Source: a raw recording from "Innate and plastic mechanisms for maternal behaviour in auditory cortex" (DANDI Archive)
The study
Mouse pups away from the nest emit ultrasonic distress calls, and virgin females can learn to retrieve them while co-housed with a mother and litter. The authors imaged calcium in excitatory or inhibitory auditory cortex neurons of female mice during pure tones, recorded pup calls and calls morphed in tempo, to ask how much of the cortex's sensitivity to pup calls is innate and how experience and oxytocin shape it.

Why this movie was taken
It samples a pup-experienced, co-housed virgin female (mouse EV42, C57BL/6), left auditory cortex in vivo, while pup calls with changed intervals between syllables were played. Sound times are not stored. One grey two-photon panel shows a calcium indicator (type not recorded) in excitatory neurons; a cell brightens as calcium rises with firing. The clip is an excerpt (raw frames 840-1073 of 1220), 0 to 58.62 s, 230 frames at about 3.9 per second. A 5-frame (1.3 s) running mean and slight smoothing blur fast events; fine flicker is photon noise. Contrast is fixed; motion and bleaching are uncorrected. Scale is not recorded; the picture may be rotated or mirrored.

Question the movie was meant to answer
Do excitatory neurons change in brightness while tempo-morphed pup calls are played, and if so which cells, when and for how long?

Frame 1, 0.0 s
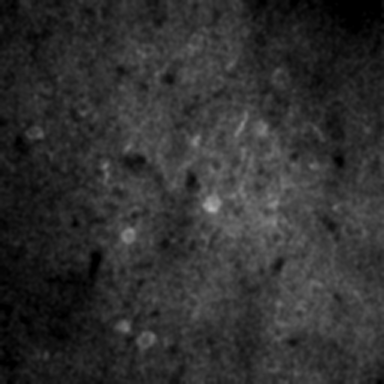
This patch of auditory cortex holds excitatory neurons embedded in neuropil, the mesh of dendrites and axons that carries their inputs and outputs. Sound-driven input arriving through the thalamus and local circuits depolarises these cells, while inhibitory neurons, unlabelled here, limit how many fire and for how long. Each spike opens voltage-gated calcium channels; calcium binds the indicator, then is pumped out or buffered over hundreds of milliseconds or longer, so brightness is a slowed trace of firing. The experiment probes whether syllable timing in pup calls decides which neurons respond in a female that has lived with pups.

At this moment only a few somata stand out from the diffuse neuropil, in keeping with the sparse firing known from superficial auditory cortex. Several are rings with dim centres, as expected when the indicator fills cytoplasm but is kept out of the nucleus. The brightest, near the middle of the field, looks more filled: it may have raised calcium, heavy expression, or a soma cut off-centre. Short bright threads are probably dendrites, and the dark gaps are probably blood vessels, with some smaller ones unlabelled cell bodies. A single frame cannot separate firing from expression, so this serves as the reference for later changes.

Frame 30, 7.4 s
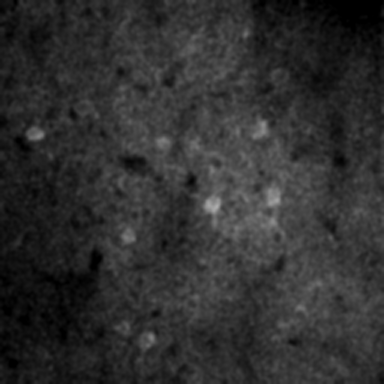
One excitatory neuron fires strongly while several others and the neuropil around them stir weakly at the same moment. The strong one is the ring-shaped soma left of and below the central cell. It goes on fading from an earlier burst until about 3 s, rises from 3.6 s, loses its dim centre as it peaks near 5.1 s, then declines through 7.4 s. This fast rise and slower fall fits a burst of spikes followed by calcium clearance. A short process beside it and separate threads brighten at 4.9 s and are mostly gone by 6.1 s, probably dendrites or axons carrying calcium signals.

The soma above the large dark gap rises with the flare and stays up, the cell right of centre steps up, and a soma near the lower edge brightens briefly. The neuropil rises about 7% across most of the field at 4.6 s, so many fine processes were probably active together, as in a sound response or a spontaneous network event. The far-left cell climbs slowly throughout, while the central cell stays steady, favouring high expression or sustained calcium. Because the flaring cell was already elevated at 0.0 s, that frame is not its resting baseline. Without sound times, call-evoked and spontaneous firing remain indistinguishable.

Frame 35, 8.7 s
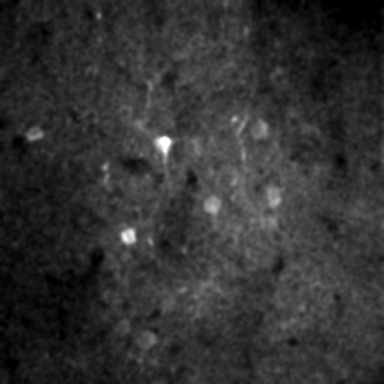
Two excitatory neurons now fire strongly and nearly together. The soma beside the large dark gap starts brightening by 7.9 s, and the ring-shaped cell that flared earlier follows by 8.2 s; both are still rising at 8.7 s. They reach half of their rise within about 0.2 s of each other, too close for the 1.3 s averaging to order them. The first neuron becomes a filled pear shape with a tapering process below and fainter branches above, probably dendrites into which spikes propagate and open calcium channels. Threads and spots elsewhere brighten too, probably processes of neurons outside this plane.

Both cells also brightened around 3.6 to 5 s, and the neuropil again rises with them, though by only about 5%. This repeat suggests shared drive, perhaps from a sound or a spontaneous network event. Recruitment is still selective: the central, far-left and right-of-centre somata rise by only a few per cent, no more than the surrounding neuropil could account for, and the two ring-shaped and filled cells near the lower edge stay flat.

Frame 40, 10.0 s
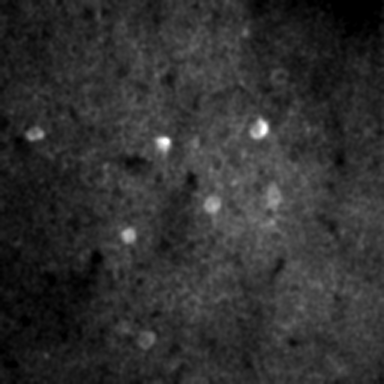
Activity is passing from the first pair of excitatory neurons to a third. The pear-shaped cell and its partner hold their peak until about 9.2 s, then dim together, with the partner falling further by 10.0 s. Their firing has probably slowed or stopped, leaving pumps and buffers to clear the calcium. The pear cell's fine branches fade before its soma, as expected where a large membrane area relative to volume speeds calcium removal.

Meanwhile the soma beside the bright threads climbs steadily from 9.0 s, its cytoplasm brightening as a crescent around a dimmer nucleus. The threads fade as it rises, so they probably belong to other neurons, although a focus shift could also remove them. This cell starts roughly a second after the pair, which may reflect tuning to a later syllable, slower recruitment through local circuits or independent spontaneous firing. The central soma stays nearly constant, so the change is cell-specific rather than field-wide.

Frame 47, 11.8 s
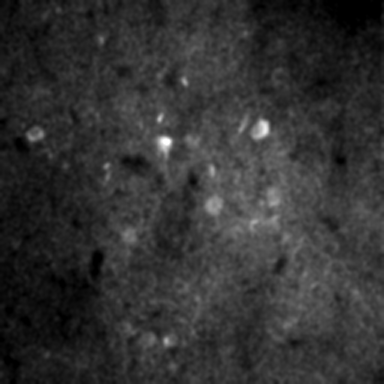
The pear-shaped neuron fires again, and a small soma near the lower edge joins it, while its earlier partner barely responds. The pear cell's calcium falls until about 10.8 s, then rises from 11.3 s, and the process below it fills in again. The lower soma, right of the ring-shaped cell there, doubles in brightness between 10.5 and 11.8 s. The partner instead sinks to a dim disc by about 11 s. So the first pair is not locked together: an input may have reached the partner too weakly, or inhibition or adaptation may have held it back. The third neuron stays bright to about 11.8 s, suggesting prolonged firing or slow clearance.

Threads and spots reappear with the pear cell's rise, including the thread beside the third neuron, and the neuropil brightens with them, so many processes are probably active. The resting tissue pattern also begins to change slightly here, so a small movement of the focal plane may add to some of these brief threads, but it hardly explains the large somatic rises.

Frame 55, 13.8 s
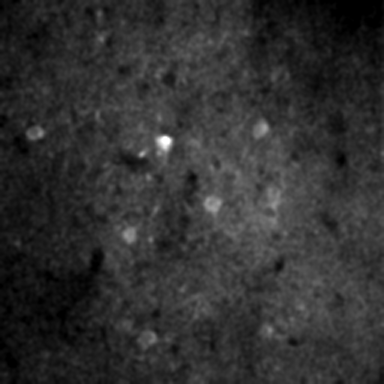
The pear-shaped neuron fires on to a second peak while the third neuron falls quiet. The pear cell's soma and descending processes are brightest at about 12.5 to 13.1 s; by 13.8 s the processes have faded and the soma is only slightly dimmer, so firing has probably slowed and calcium is clearing. The third neuron declines steadily to a faint soma, with no new rise to suggest renewed firing, and the small soma near the lower edge fades as after a brief burst. Its earlier partner climbs slowly from about 11.5 s to a peak near 13.3 s, roughly a third of its previous flare, so a weak, drawn-out response is likely. The neuropil crests about 7% above its earlier level near 12.2 s, so these cells again fire within a wider wave of activity.

The focal plane probably moves slightly here: a long straight process comes and goes, new spots appear and the resting tissue pattern differs most from the rest of the clip. The thread beside the third neuron now fades along with it, so its timing does not settle which cell owns it. Focus may also contribute a little to the partner's return.

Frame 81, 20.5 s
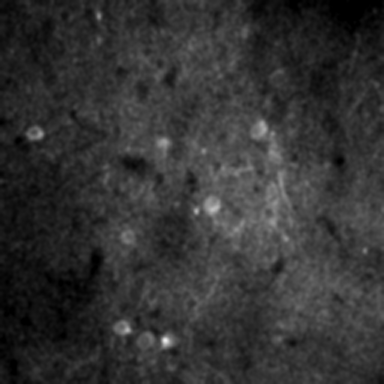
The active set of excitatory neurons turns over after a quiet spell, and the whole local network starts to wake. The pear-shaped neuron dims markedly by 14.8 s, is faint by 16.1 s and merges with the neuropil by 17.2 to 18.2 s, as expected if firing stops and pumps clear its calcium over a few seconds. Its earlier partner also fades by 14.8 s. Few cells stand out until about 19.5 s, although the central soma stays bright, so the lull is not a loss of signal.

From about 19 s the neuropil rises across almost the whole field, reaching about 8% above the lull by 20.5 s. Two neurons near the lower edge brighten with it, the right one most, while the ring-shaped cell between them hardly changes. Long branching processes emerge right of centre, probably dendrites or axons, the pear cell begins to climb, the partner shows a weak rise and the far-left cell brightens. Many cells and processes brighten together while quiet cells keep their brightness, which fits a network event better than a focus change; a new sound could drive it, as could spontaneous activity.

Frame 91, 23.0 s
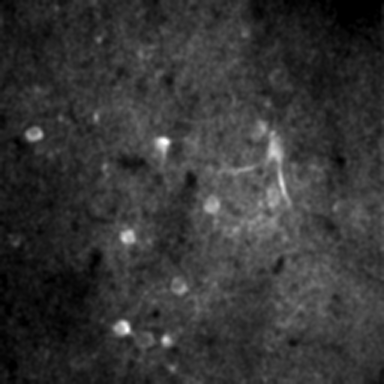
The excitatory neurons now fire within a wave of network activity that lifts the neuropil over nearly the whole field, to about 11% above the lull near 21.5 s. The right neuron near the lower edge peaks around 21.4 s, the left one comes up with it, and a previously invisible soma below the centre more than doubles by 21.8 s, showing a dim nucleus. The pear-shaped cell, rising since about 20 s, is bright from 21.8 s and refills its descending process. These cells crest within about a second of each other, so a common input or recurrent excitation probably recruits them.

The earlier partner is the exception. It first sinks into the neuropil, then climbs abruptly between 22.5 and 23.0 s, as the left lower neuron and pear cell rise again, which looks like the start of a second pulse. The right lower neuron keeps dimming as its calcium clears, so recruitment differs from pulse to pulse, with input weights or local inhibition deciding who joins.

The branching processes right of centre brighten and converge on a triangular swelling, so they are probably dendrites of one neuron, perhaps meeting a grazed soma. The far-left cell also gains steadily, probably from firing, while the nearly steady central cell stays out of the event.

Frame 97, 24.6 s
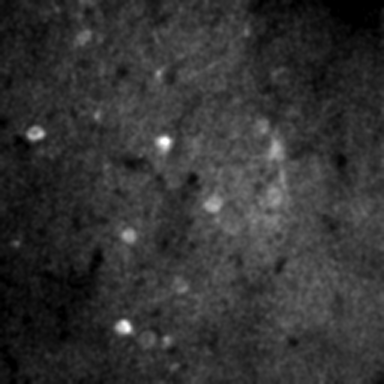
Excitatory neurons fire a second, near-synchronous pulse and then fall away at different speeds. The earlier partner, the pear-shaped cell, the left neuron near the lower edge and the soma below the centre all peak between about 23.6 and 24.0 s, as the neuropil reaches its second crest. Their closeness favours a shared input or recurrent excitation. The partner and the soma below the centre drop within a second to dim discs, fitting short bursts followed by calcium clearance. The pear cell and lower left neuron also pass their peaks but remain brighter at 24.6 s, which may mean longer firing or a larger calcium load. The lower right neuron, active in the previous pulse, only continues to fade.

The dendrites right of centre fade steadily, the sideways branch almost vanishing while the triangular swelling persists. Thin branches can clear calcium faster than a soma, and spikes do not load all branches equally (in cortical slices some sister branches get little calcium, PMC8979587).

A faint soma appears near the upper left edge from about 24 s, after the others have peaked. It is probably a late recruit, though a brief appearance through focus cannot be excluded for so faint a cell. The central soma remains nearly steady.

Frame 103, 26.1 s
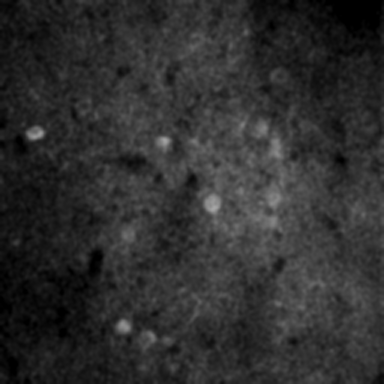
The network event ends: the active excitatory neurons and the neuropil return to quiet together, with no other soma taking over firmly. The pear-shaped cell and the left neuron near the lower edge dim from about 24.1 s without a rebound, and by 26.1 s they are well below their peaks. The smooth decline over about two seconds fits pumps and buffers clearing calcium after spiking ends. The earlier partner fades to a faint disc, the lower right neuron nearly disappears and the soma below the centre is lost in the background. Over the same interval the neuropil falls from its crest to about its level before the event, so input and recurrent activity have probably subsided across the patch rather than in these cells alone.

The late upper-left soma peaks near 24.8 s and is almost gone by 25.6 s, a transient of one to two seconds that fits a brief burst. The dendrite right of centre fades too. The far-left soma dims later than the rest, and the still-bright central soma argues against a field-wide loss of signal.

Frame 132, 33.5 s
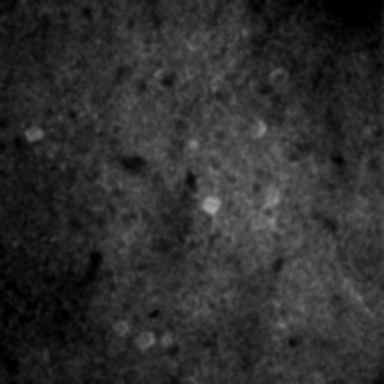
The excitatory neurons pass through a mostly quiet spell, broken by one slow rise and one brief flare, and the neuropil sinks to its lowest level of the clip so far near 30.5 s. The pear-shaped cell merges with the neuropil by about 29.7 s, with its earlier partner and the left neuron near the lower edge fading alongside it. Apart from a very small bump in the pear cell and partner near 28 s, this continued decline fits calcium clearance after firing stops.

The third neuron brightens again from 27.4 s to a modest peak around 28.7 to 29.7 s, its cytoplasm a crescent around the nucleus, then declines slowly. The lower right neuron instead flares around 32.0 s and is a dim ring by 33.5 s, probably after a short burst. Its left neighbour, which brightened with it near 20.5 s, stays quiet, so that pair is not locked together.

Threads and a bright spot appear far to the right during the flare, either processes carrying calcium signals or a focal shift. The ring-shaped cell beside the flaring soma barely changes, which favours firing there.

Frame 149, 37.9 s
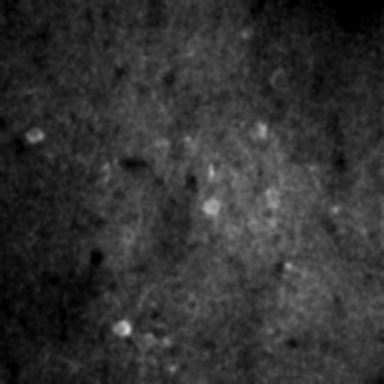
Excitatory neurons leave the quiet spell one at a time, then one fires hard as activity spreads to many fine processes. The earlier partner begins rising by 34.3 s, peaks weakly near 35.5 s and fades by 37.1 s, as after a brief burst followed by calcium clearance. The third neuron, a crescent around its nucleus, brightens more slowly to about 36.6 s, then dims.

The left neuron near the lower edge is still faint at 37.1 s but bright and filled by 37.9 s, a rise fast enough to suggest a strong spike burst. Its right-hand companion, faded since 33.5 s, brightens only weakly, while the ring-shaped cell between them hardly changes. The two have now risen both together and separately, so any shared input is probably partial.

Spots and short threads appear with this burst, including one above the central soma, and the neuropil rises about 7% from its trough near 36.5 s. They are probably active dendrites and axons at the start of another network event. The far-left and central somata do not rise with them, so the event is still recruiting few cell bodies.

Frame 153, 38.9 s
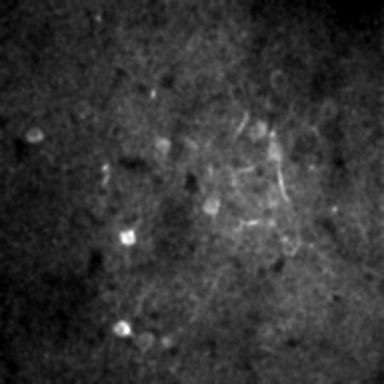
The earlier partner now fires a strong burst, joining the left neuron near the lower edge as the network event builds. The partner is barely visible at 37.9 s, shows a ring by 38.1 s and climbs through 38.9 s until its dim centre nearly fills. Such a fast rise suggests many spikes in quick succession, far more than its weak response near 35.5 s. The left neuron, already bright, stays high, so the two overlap, with the partner about half a second behind. The pear-shaped cell rises only modestly, so its coupling to the partner varies, as expected if shared input is weighted differently or gated by inhibition.

Right of centre, an elongated swelling, its descending process and its sideways branch brighten together, probably a dendrite with part of its soma, while separate threads appear nearby. The neuropil climbs with them to about 11% above its trough. The central and far-left somata stay level, so they stand out less against this rising background and have not yet been recruited.

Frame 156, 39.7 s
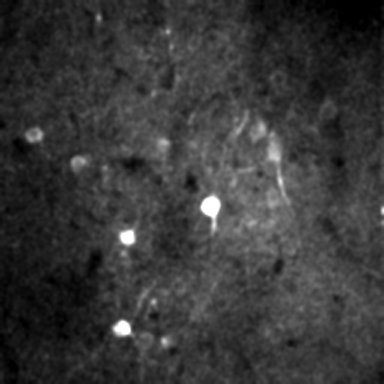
The central neuron, steady until now, fires a very strong burst as network activity reaches its highest level so far in the clip. Its soma brightens slightly by 39.2 s, then fills past the top of the display range by 39.4 s, while a process below it lights up, probably a proximal dendrite where back-propagating spikes open calcium channels. Averaging blurs the exact onset. This large reserve argues against calcium that was already near saturating the indicator, so its earlier steady brightness more likely reflected strong expression, with moderate ongoing firing still possible.

The partner and lower left neuron also climb further, so firing probably continues in both after starts staggered over about a second. A previously invisible soma between the far-left cell and the dark gap appears at 39.4 s, bright around a dim nucleus, and nearly triples in brightness by 39.7 s; the far-left cell brightens too. With the neuropil about 16% above its trough almost everywhere, these are probably further recruits. The pear-shaped cell stays at its modest level, so recruitment remains selective.

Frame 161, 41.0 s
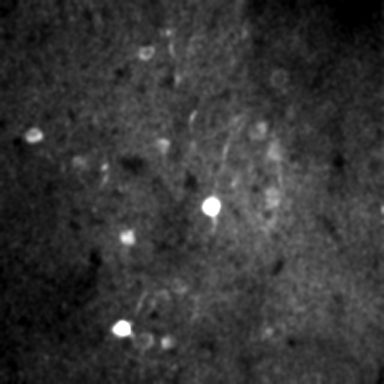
The overlapping bursts now separate by duration while late recruits take their turn. The earlier partner leaves the top of the display range at about 40.5 s and keeps dimming to 41.0 s, so its firing has probably slowed and its calcium is clearing. The central and lower left neurons remain clipped, which hides whether they still fire or have begun a slow decline. The central cell's lower process fades from 40.4 s while its soma stays bright, as expected if a thin branch clears calcium sooner.

The soma beside the far-left cell peaks at 40.2 s and is mostly gone by 41.0 s, a burst of about a second. The lower right neuron peaks modestly near 40.4 s, a ring-shaped soma near the upper edge lights up from 40.2 s, and the far-left cell gains further. Activity therefore passes to different neurons as the first ones quieten, perhaps through recurrent excitation followed by inhibition.

A fine process running up from the central soma shows best around 39.9 to 40.4 s, possibly another of its dendrites, though it could be a fibre passing by. The elongated swelling right of centre and its descending process dim as the neuropil begins to fall, while the soma below them brightens modestly.

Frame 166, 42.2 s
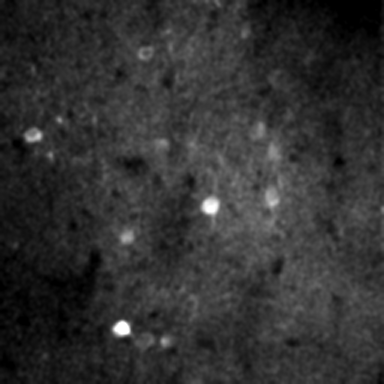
The burst is ending cell by cell, with calcium clearing faster in the earlier partner than in the other two strong cells. That neuron dims steadily from 41.0 s to a soft disc, with no rebound to suggest renewed firing. The central soma shrinks from about 41.2 s and is only just clipped by 42.2 s, so its firing has probably slowed too; a large calcium load could prolong its recovery. The lower left neuron began brightening before both, yet stays clipped, which favours longer firing or a larger load, although clipping hides any early decline. The neuropil falls over the same interval, so the network event as a whole is subsiding.

Small responses still break through. The pear-shaped cell brightens again to about 41.5 s and then fades, probably a weak burst, and the ring near the upper edge peaks near 41.2 s. The soma below the elongated swelling becomes a clearer oval from about 41.7 s while the swelling dims, so it is probably firing modestly on its own schedule. The far-left soma stays bright, arguing against a field-wide loss of signal.

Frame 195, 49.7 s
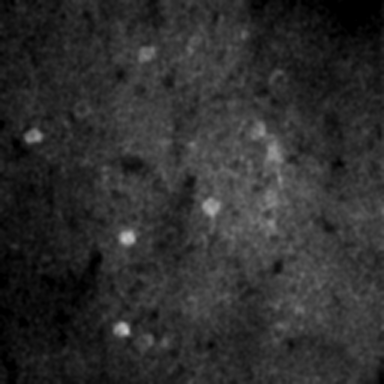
The excitatory neurons fire in three further pulses with changing members. First, the central neuron bursts again: it dips to 42.7 s, climbs back past the display limit by 43.0 s with its lower process, peaks near 44.0 s, then declines towards its old level by 47.1 s. The lower left neuron, the far-left cell and the ring near the upper edge peak within about half a second of it, suggesting shared drive.

About a second later the earlier partner follows. It sinks to a faint disc by 43.5 s, rises from 44.0 s, is clipped near 45.1 s and fades by 47.1 s. The pear-shaped cell peaks with it and the lower right neuron slightly later.

A third pulse at 48.4 to 48.9 s brings back the partner, the lower left neuron, the upper ring and the dendrites right of centre, but not the pear or central cell. Any shared input thus recruits each cell unreliably. The partner's recent peaks, near 35.5, 40, 45 and 49 s, might follow repeated calls, but spontaneous events could be spaced similarly.

The lower left neuron stays partly clipped to about 46.3 s, with a second rise inside that plateau, so repeated firing helps explain its length.

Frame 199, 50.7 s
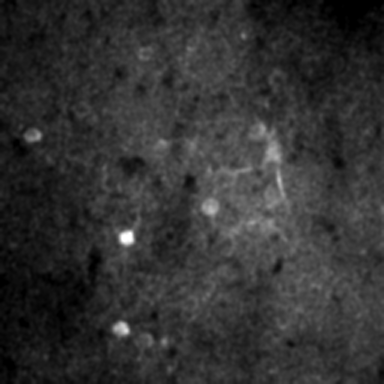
The earlier partner fires again before its calcium has cleared, stacking a new burst on the one near 49 s. Its soma is bright but steady to 49.9 s, climbs from 50.2 s and reaches the top of the display range by 50.7 s. A fine process leading up from it appears with the rise, probably a dendrite invaded by the spikes. The lower left neuron gains slightly, the pear-shaped cell stirs weakly, the central soma stays level and the ring near the upper edge keeps fading, so strong recruitment is again selective.

The neuropil rises about 7% across most of the field at the same time, so the partner fires within a wider wave of activity. The neuron right of centre regains its descending dendrite and sideways branch from about 50.2 s, in the arrangement seen near 23 s, which supports one cell owning them. It has now brightened alongside the partner several times, perhaps through loosely shared input. The resting tissue pattern shifts very slightly here, so focus may add to the branches, but it hardly explains the partner's abrupt rise or the field-wide brightening.

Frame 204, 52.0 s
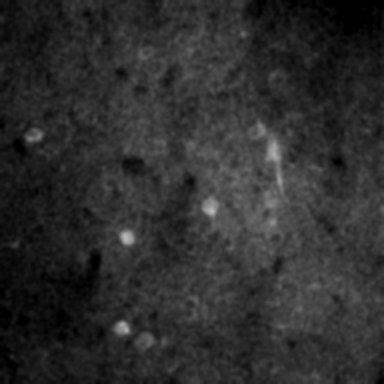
The earlier partner's stacked burst ends, and no other excitatory neuron takes over with comparable firing. Its soma stays clipped to about 51.4 s, then dims through 52.0 s to well below the display limit, so spiking has probably slowed or stopped while pumps and buffers clear the calcium. The process above it fades over the same period, which fits a dendrite of this cell. The lower left neuron also dims gradually and the pear-shaped cell merges with the neuropil, whereas the central soma holds nearly steady. The neuropil falls back to its level before the burst by 52.0 s, so the wider wave of activity has ended too.

Right of centre, the sideways branch fades from about 51.2 s and is almost lost by 52.0 s, while the swelling and descending dendrite persist, though dimmer. Branches of one neuron may take up or clear calcium at different rates; a slight focal shift could also remove the thinnest branch first, and explains the partner's smooth decline less well. The ring-shaped cell near the lower edge keeps its brightness and simply stands out as its surroundings fade.

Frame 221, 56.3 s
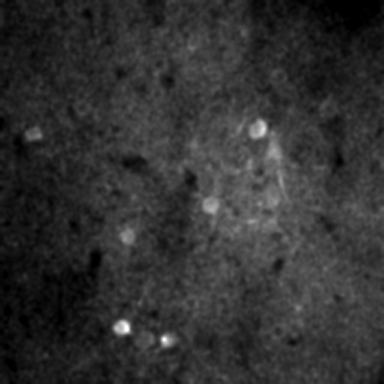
The two neurons near the lower edge now fire together twice, and on the second occasion a third cell joins them. The left one fades to about 52.8 s, brightens to the top of the display range by 54.3 s, dims by 55.5 s and is clipped again at 56.3 s. Its right-hand companion follows the same course, rising modestly at first and far more strongly the second time. This renews the case for shared input, although their separate bursts earlier mean the coupling is partial.

The first rise also carries a small, brief response in the earlier partner at 54.0 s, preceded by the ring near the upper edge at about 53.5 s; that ring has now brightened repeatedly, so it is probably a firing neuron. The soma beside the triangular swelling, the third neuron, stays faint through 55.5 s, then jumps to a bright crescent by 56.3 s.

The neuropil barely rises with the first event but climbs several per cent with the second, along with new threads, so the second recruits the network more widely. The ring-shaped cell between the lower pair and the central soma stay nearly steady, favouring firing for the large rises.

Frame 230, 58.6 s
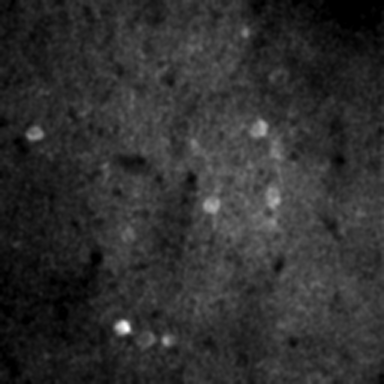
The joint burst near the lower edge peaks and then subsides in both neurons. They strengthen together to about 57.1 s; the right one then dims steadily to a modest disc by 58.6 s, so its spiking has probably slowed while calcium clears. The left one also declines from about 57.6 s and has almost left the display limit by 58.6 s, though it remains bright, fitting somewhat longer firing or a larger calcium load. The third neuron peaks near 56.8 s and then fades. The earlier partner shows a small rise to about 57.1 s before sinking towards the neuropil, and the neuropil crests near 56.5 to 57 s and falls with them, so these cells fired within one more wave of shared activity.

The soma below the triangular swelling brightens by about 57.3 s and stays a clear oval to 58.6 s as the swelling and its dendrite fade, so it is probably firing separately from them. The central soma holds steady.

The clip thus shows sparse bursts lasting seconds, many of them grouped in field-wide waves that recruit different members each time; without sound times, none can be assigned to a call or tempo.

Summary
Excitatory neurons in this auditory cortex patch fire in sparse bursts, many of them grouped in waves that also lift the neuropil across most of the field. Spikes open calcium channels, calcium binds the indicator, and pumps and buffers then clear it, so each soma rises quickly and fades over seconds. Inhibition, unseen here, probably limits which cells fire and for how long.

Waves peak near 4.6, 9, 12, 21.5-24, 39.5, 51 and 56.5 s. The earlier partner flares near 5 s and joins the pear-shaped cell at 8.2-9.2 s; the pear cell peaks again at 12.5-13.1 s. After a lull, the lower pair, the pear cell and a soma below the centre fire near 21.5 s, and the pear cell, partner, lower left cell and soma below the centre peak together near 23.8 s; most fade by about 26-30 s. The lower right neuron flares near 32 s. From 37.9 s the lower left neuron, partner and central neuron fire in turn, with late recruits to about 41 s. The central neuron bursts again near 44 s, the partner fires repeatedly until 51 s, and the lower pair fires together near 54.4 and 57 s. Small focus shifts near 12-13 and 50-51 s leave some threads uncertain.

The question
The movie answers this partly. Excitatory neurons clearly change brightness during the recording, but without sound times no change can be tied to a call or tempo. The best-supported cells are the pear-shaped neuron (8-10, 11.3-14 and 20-26 s), the partner (many bursts, strongest near 5, 9, 23.6, 40, 45 and 51 s), the central neuron (39.4 to about 42.7 s, then 43 to 47 s) and the lower left neuron (20-26 s, 37.9 s to about 47 s, near 48.6 s, then 54-58.6 s). The lower right neuron (strong near 21.4 and 57 s), third neuron (10-12 and 56-57 s), soma below the centre (21-25 s), ring near the upper edge (repeatedly from 40 to 54 s) and far-left cell (slow rises near 24 and 44 s) also respond. Most events last one to several seconds. The 33.5 s frame shows a quieter state. Averaging and clipping blur onsets and peaks.

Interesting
1. Cells and neuropil rise together far more than expected if each cell's timing were independent, with the neuropil gaining about 16% in displayed brightness at 39.5 s. In mouse visual cortex, neuropil calcium likewise follows large, spatially coherent populations of processes (PMC5519560). I am confident of the shared waves, but not whether calls or spontaneous network states cause them. Sound times over many repeats, with a silent control, would decide.

2. The central neuron stays nearly steady for 39 s, then fires two very large bursts about 4 s apart. It is recognisable in two other recordings from this mouse, one of them with unaltered calls, and bursts rarely but strongly there too; at least one of its bursts in each is joined by the soma beside the far-left cell, as here near 40 s. The two probably share an input or belong to one recurrent group. Confidence is moderate. Repeating each tempo many times, with and without local inhibition suppressed, would test what gates them.

3. Membership changes from wave to wave: the lower pair rises together near 21.5, 54.4 and 57 s, but the right cell flares alone near 32 s, and the left cell stays partly clipped for about 8 s from 38.1 s while its companion rises only modestly. Part of that plateau is a second burst near 44 s; the rest could mean longer firing, a larger calcium load or more indicator. Confidence is low to moderate. Paired electrical recordings and unclipped imaging would distinguish these.

